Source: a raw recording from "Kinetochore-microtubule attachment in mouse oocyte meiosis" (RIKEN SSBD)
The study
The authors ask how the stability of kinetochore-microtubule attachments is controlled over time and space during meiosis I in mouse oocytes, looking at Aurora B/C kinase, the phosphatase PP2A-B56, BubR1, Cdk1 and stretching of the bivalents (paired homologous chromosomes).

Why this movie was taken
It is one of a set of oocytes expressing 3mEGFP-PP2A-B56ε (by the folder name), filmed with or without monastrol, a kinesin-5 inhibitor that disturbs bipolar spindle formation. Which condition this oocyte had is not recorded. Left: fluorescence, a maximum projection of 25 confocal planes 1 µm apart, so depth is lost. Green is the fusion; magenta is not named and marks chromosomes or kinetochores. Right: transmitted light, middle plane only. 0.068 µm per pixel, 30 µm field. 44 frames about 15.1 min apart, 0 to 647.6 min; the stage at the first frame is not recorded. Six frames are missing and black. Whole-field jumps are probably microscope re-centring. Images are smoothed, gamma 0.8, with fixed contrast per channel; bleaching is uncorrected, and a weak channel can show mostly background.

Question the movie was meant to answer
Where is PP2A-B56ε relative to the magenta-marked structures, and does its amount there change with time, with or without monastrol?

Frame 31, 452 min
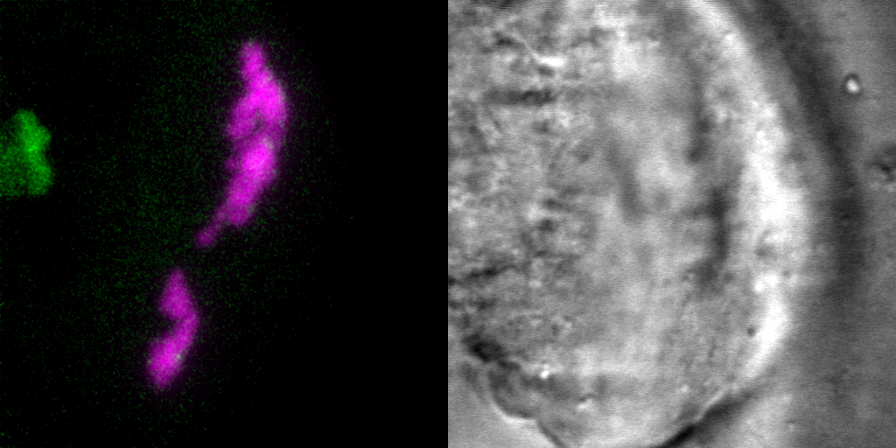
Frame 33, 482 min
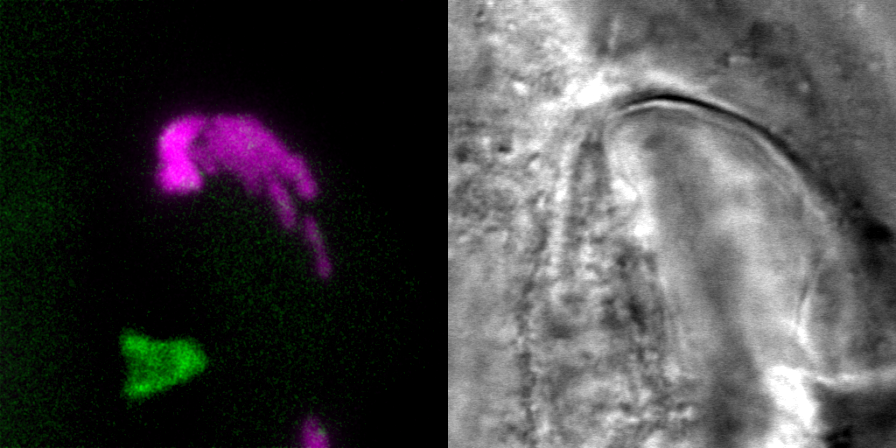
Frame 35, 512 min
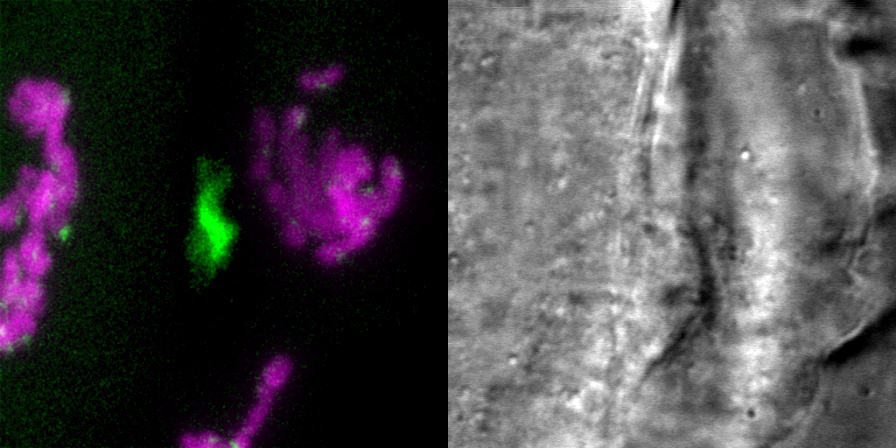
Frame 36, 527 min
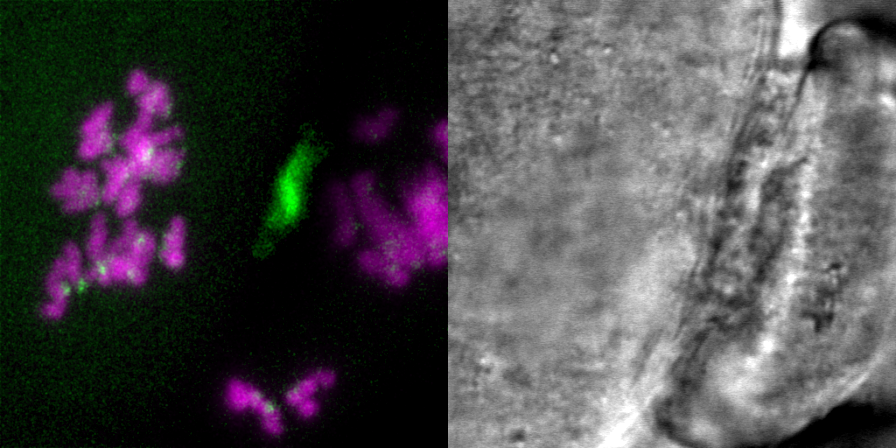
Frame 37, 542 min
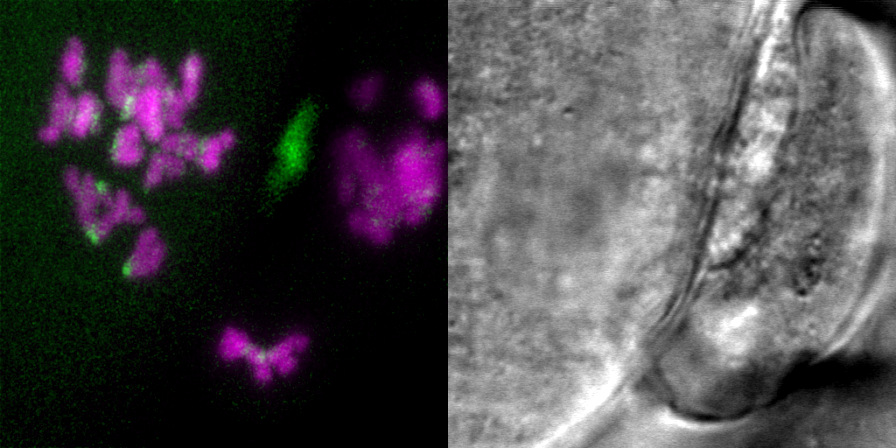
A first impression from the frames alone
PP2A-B56ε builds a strong central-spindle pool at anaphase I that outlives the return of kinetochore foci. Seen: by 452 min distinct kinetochore foci are lost and a bright chromatin-free PP2A-B56ε patch is present. By 512 min it lies between the two chromosome sets. It narrows along the cell boundary and fades almost to background by 648 min. By the earlier measurement its total signal rose about 20% from 467 to 512 min, while kinetochore foci were returning, so it is not simply a kinetochore pool moving out and straight back. Known: PP2A-B56 acts with KIF4A at the anaphase central spindle in human cells. Inference: in oocytes B56ε may regulate midzone assembly or timing during the very asymmetric first division, alongside its kinetochore role.

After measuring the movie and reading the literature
Phosphatase tag gathers between separating egg chromosomes
In two of three filmed mouse eggs that divided, a tagged phosphatase largely left the chromosomes and formed a bright body between the separating sets; in the egg followed longest, this body sat between egg and polar body and faded over about three hours.

At the first meiotic division the oocyte pulls paired chromosomes apart and pinches one set into a polar body. The decisive tests, a microtubule marker, endogenous staining and a tag-only control, do not exist in this dataset, and one dividing oocyte speaks against a general claim. What can be said is that a bright patch of tagged B56ε forms in two of three dividing oocytes.

In the main movie kinetochores are strongly marked until 422 min. After one missing frame, at 452 min, focus contrast has fallen from 0.31 to 0.09, close to but above chance, and a bright chromatin-free body is present. Weak foci survive, so 'lost' should read 'much reduced'. The body is about 6 x 4-5 µm, U- or V-shaped and far brighter than the field. Once both sets are in view, at 512 min, it lies between them. It narrows to a bar in the gap between oocyte and polar body, fades about fourfold in 75 min and falls below threshold at 648 min. Cytoplasmic green ends no lower than before anaphase. Signal meanwhile rebuilds on the meiosis II chromosomes.

L7 repeats it and supplies the onset: at frame 27 foci are dimming on separating chromosomes and faint green structures lie between them; by frame 29 there is a bright bar. L15 never divided and shows no late patch. L2 separated its chromosomes with no patch in nine measured frames. Its kinetochore signal falls through meiosis I where main's rises, so it may differ in condition, health or construct, but this was not shown.

The best reading is a central-spindle pool that becomes a midbody remnant. Position, shape and timing are seen; the microtubules and the cause are not. Maximum projection loses depth and could misplace a body, but turning views and the repeat make that unlikely; it does make the amounts approximate. The first reader's argument against relocation fails: the 23% rise is partly saturated and view-dependent, and the pre-anaphase chromatin pool exceeded the patch. L7 alone suggests release followed by recruitment. A role in asymmetric division is untested, and accumulation through overexpression is not excluded.

The source abstract concerns kinetochore recruitment only; the paper was unavailable. The nearest paper opened shows B56 on the anaphase I central spindle of worm oocytes, and in human cells PP2A-B56 works there with KIF4A. No mouse oocyte report turned up in ten searches, and passages found in a review on this subject do not mention it. What may be new is the mouse case and the long-lived boundary remnant, the latter from one oocyte.

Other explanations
1. Overexpressed tag trapped in the dense midzone/midbody (about 25%). For: tagged exogenous construct, no endogenous stain, no tag-only control. Against: specific kinetochore foci in the same cell; B56 is known on anaphase spindles elsewhere. Not excluded.
2. Aggregate, debris or autofluorescence in the perivitelline gap (about 5%). Against: same stage, place and size in two oocytes, begins inside the spindle in L7, orderly shape change and decay.
3. Kinetochore pool simply moving to the midzone (about 40% as the main source; compatible with the best explanation). For: the pool was large enough. Against: L7 ordering, n=1. The first reader's argument (patch rises while foci return) does not exclude it.
4. Monastrol-altered spindle gives an unusual midzone (about 10%). Condition of each oocyte unrecorded; main and L7 both later formed a bar-like meiosis II plate.
5. The patch is variable, not a regular step (about 30%). L2 lacks it. L2 foci were strongest early (0.40-0.43) and fell to 0.26, opposite to main's rise, so construct, condition or health may differ, or the patch lay outside the 25 µm stack or in missing frames 29, 32, 33. None of these was shown.
6. Projection effect: a body above or below the spindle could be projected between the sets. Depth is lost, so this is not excluded frame by frame; persistence through turning views in main and the repeat in L7 make it unlikely (about 5%).

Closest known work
Nearest, PMC7787666 (opened): C. elegans oocyte meiosis I; B56 subunit PPTR-1 is exclusively on the central spindle in anaphase I, PPTR-2 there and on chromosomes, and the PP2A scaffold concentrates there and disappears by late anaphase; depends on the BUB-1 LxxIxE motif. Same: oocyte, anaphase I, B56, central spindle. Left as new: mouse, B56ε, and the long-lived fading remnant at the polar body boundary (seen in one oocyte).
PMC12357305 (opened): review proposing that once BubR1 is gone KIF4A redirects PP2A-B56 to the central spindle. Same switch, mitosis; its oocyte passages read mention no midzone pool.
PMC7108865 (opened): cites Bastos 2014 for KIF4A-PP2A-B56 at the anaphase central spindle. The Bastos paper was not found; a guessed id was unavailable.
PMC7072534 (opened): review of PP2A-B56 in mouse oocyte meiosis I; speculates on spindle-elongation substrates in anaphase I; no midzone or midbody B56 passage came up.
PMC6398977 (opened): human B56 isoforms at centromere/kinetochore; no midzone in passages found.
PMC10979585 (abstract only): KIFC3 moves from centromere to midbody in mouse oocytes; same itinerary, different protein.

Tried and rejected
Bleed-through or chromatin: rejected, no magenta in patch. Display saturation: none at 452-482 min, up to 8% at 512; distorts the peak only. Bleaching as sole cause of the fade: unlikely, cytoplasmic green at the end matches metaphase, though new synthesis could mask bleaching. 'The 20% rise disproves kinetochore transfer': rejected. Detector false alarms: 26 objects in L15 (frames 3-10) and 42 in L2 (frames 4-13, plus two small ones at 28), all dim (mean about 0.17) high cytoplasm, against 0.34-0.59 for L7 patches. L2 as a tag-only control: not accepted. Last two searches were refused for quota.

